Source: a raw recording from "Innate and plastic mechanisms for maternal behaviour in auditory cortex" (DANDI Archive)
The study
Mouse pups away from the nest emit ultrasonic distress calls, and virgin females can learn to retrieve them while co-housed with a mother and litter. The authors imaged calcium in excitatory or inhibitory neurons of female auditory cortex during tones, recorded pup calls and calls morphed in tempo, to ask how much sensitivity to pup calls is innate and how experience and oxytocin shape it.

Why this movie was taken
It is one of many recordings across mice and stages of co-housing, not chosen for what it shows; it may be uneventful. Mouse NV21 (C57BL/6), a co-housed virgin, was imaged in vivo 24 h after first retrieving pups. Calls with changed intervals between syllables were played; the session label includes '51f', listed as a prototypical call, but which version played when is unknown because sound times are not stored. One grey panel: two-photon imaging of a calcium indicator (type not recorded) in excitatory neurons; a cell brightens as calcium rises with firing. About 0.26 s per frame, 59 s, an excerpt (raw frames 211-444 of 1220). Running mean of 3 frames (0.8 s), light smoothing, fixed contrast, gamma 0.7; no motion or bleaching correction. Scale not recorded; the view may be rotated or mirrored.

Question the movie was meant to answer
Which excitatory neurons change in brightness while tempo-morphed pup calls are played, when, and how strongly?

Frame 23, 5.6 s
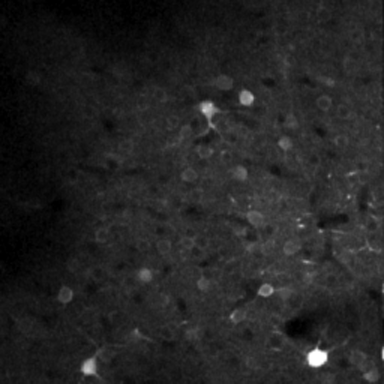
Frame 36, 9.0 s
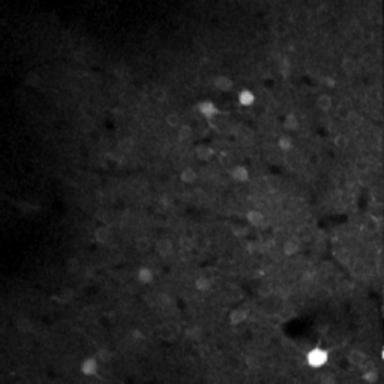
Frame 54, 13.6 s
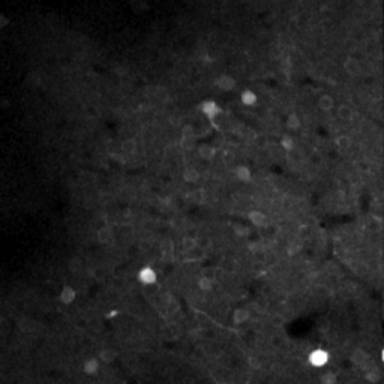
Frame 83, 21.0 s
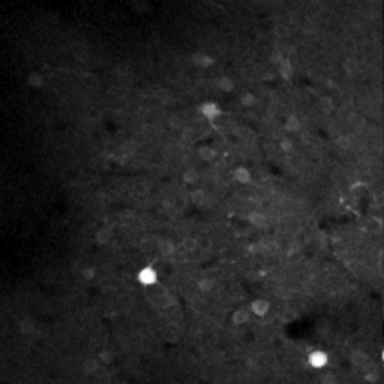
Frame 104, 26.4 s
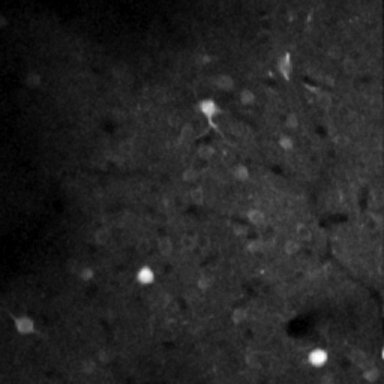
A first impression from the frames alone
Two distant nucleus-filled neurons swing slowly and roughly in antiphase. Seen: the neighbour is high near 6.7-12 s and 29-42 s. The round cell is dim near 5.6-10 s, saturated near 19-25 s, dim again by 36-45 s and saturated near 54-59 s. As one rises the other usually falls, with roughly 25-35 s between successive highs of the same cell. Both are moderately bright at 0-1.5 s and both fairly dim at 45.6 s, so the relation is not strict. Established: single action-potential bursts give transients of about a second, and brain state fluctuates over tens of seconds. Inference: the cells may be pushed in opposite directions by an infraslow state or by competing inputs, or each may be an independent slow oscillator caused by heavy indicator loading. The notes describe each swing but not this reciprocity. Two cycles are too few to exclude chance.

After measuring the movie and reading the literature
Two neurons swing slowly, mostly in opposition
In one minute of film two distant cells in a mouse's hearing cortex brighten slowly at mostly opposite times, and two cycles in one pair are too few to tell coincidence from a real opposing influence.

What could not be tested comes first: there are no sound times, pupil, locomotion or focal series, and only 232 of 1220 raw frames. Cause is therefore open.

What is seen is sound. Two filled neurons about 205 pixels apart climb within seconds and sink over five to fourteen seconds. For this minute they mostly take turns: neighbour, round cell, neighbour, round cell, with r = -0.63, negative in each of five windows. Averaging three frames cannot make swings of ten to twenty seconds, coarser binning leaves the value unchanged, and clipping only flattens peaks. The opposition is loose: the round cell rises at 33 s during the neighbour's peak, and the neighbour fades from 38 s while the round cell is still mostly low.

Whether the cells are pushed in opposite directions cannot be told. Several tests allow coincidence. Phase-randomised copies are as opposed in 10% of draws, simulated independent slow cells in 2-5%, and the pair was chosen by eye among many; the most negative of 28 bright pairs is a different one, with p 0.16. Others speak against coincidence. Cells paired across different clips reach this value in only 3 of 960 pairs, or 2 of 207 slow ones; each cell tends to fall while the other rises, beyond 97-98% of circular shifts; and 2 of 28 bright pairs are this opposed here against 0 of 140 in five other clips. The whole field has a small excess of negative pairs (0.055 against 0.044). None of the first three is corrected for having picked the pair. The surrogate test itself would miss a moderate true coupling more often than not.

The other clips of this mouse do not decide. In the second clip at the same stage r is 0.00, but the round cell is active in only 3% of frames. At baseline the tentatively matched pair gives -0.46, p 0.09.

Axial movement remains a minor possibility: a small component of distant structure follows both cells at p about 0.05, though three quiet cells vary by only 7-9%.

I lean to coincidence of independent bouts with slow decay (about 55%), over two opposed groups following a slow state or sound blocks (about 30%). Slow decay through nuclear or heavily loaded indicator is inference. Opposed slow neurons linked to arousal are already documented by spikes in prefrontal cortex (PMC6458908), so even a true effect would be a further case of that kind. The source paper could not be opened.

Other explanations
1. Two opposed cell groups following a slow brain state or blocks of sound: about 30%. For: scrambled-clip, slope and negative-tail results above; (89,367) and (267,291) correlate with N at 0.46, 0.49 and with R at -0.61, -0.51. Against: no significant recurrence of the population pattern near 29 s (p 0.96); mean of the other cells barely follows N or R (0.13, -0.25); no confirmed repeat. State and sound times untested.
2. Axial motion: about 8% as the main cause. For: a component with 3.2% of the variance of distant structure correlates -0.65 with N and 0.63 with R, p 0.048 and 0.055; shifts plus three components weaken r to -0.36 (six: -0.58; one: -0.59); the pixel shifts themselves correlate 0.45 and 0.21 with N, -0.39 and -0.30 with R; one cell at (243,173) follows R at 0.50 and N at -0.39. Against: three quiet cells vary 7-9% with |r| <= 0.22, and N changes about 18-fold; frame-to-mean structure correlation stays 0.89-0.95 and is unrelated to the cells (0.17, 0.00).
3. Direct mutual inhibition or competing inputs: about 5%. For: sign and slopes. Against: the exceptions at 33 s and 38-47 s. No test of connection is possible.
4. Clipping, bleaching, smoothing: under 2%. Against: opposite swings that recur, flat neuropil, r unchanged by binning.

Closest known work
Nearest: PMC6458908 (Okun 2019; opened at passages). Same: on slow timescales a substantial proportion of mouse cortical neurons fire opposite to the population, in two phase groups about half a cycle apart linked to arousal. Differs: spikes, prefrontal cortex, multi-hour recordings, pupil. What would be left as new is only an example in auditory cortex of a co-housed virgin, by calcium imaging, if it is not coincidence.
PMC11934222 (opened at passages): a minority of anticorrelated cortical pairs; rat frontal cortex in nonREM sleep.
PMC9699699 (opened at passages): nucleus-filled GCaMP cells and aberrant calcium oscillations; says nothing in the passages read about opposite swings.
PMC6693558 (opened at passages): autocorrelation inflates correlation variance; fMRI.
PMC8387235 (opened at passages): pup calls by photometry and units; nothing comparable in the passages read.
PMC12685297 (opening only): auditory ensembles, not opened.

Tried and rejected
My first reading, that the opposition is shown to be chance and that rises and falls are not interlocked, is withdrawn after a check. Calling the second clip decisive is also withdrawn, since R was nearly silent there.
Population recurrence near 29 s: p 0.96; the other two NV21 clips give p 0.007 (edge of the lag range, 43 s) and 0.03 (37 s), with no common period.
A first axial proxy gave 0.87 and -0.88; its mask lay near the bright cells, so it was remade.
The 0.94 correlation at about 15 s lag is the best of many lags between two slow traces and was not used.
Two other cells near the traces vary more than the quiet ones: (287,143) 18%, (166,246) 66%, with |r| <= 0.19 to either cell.

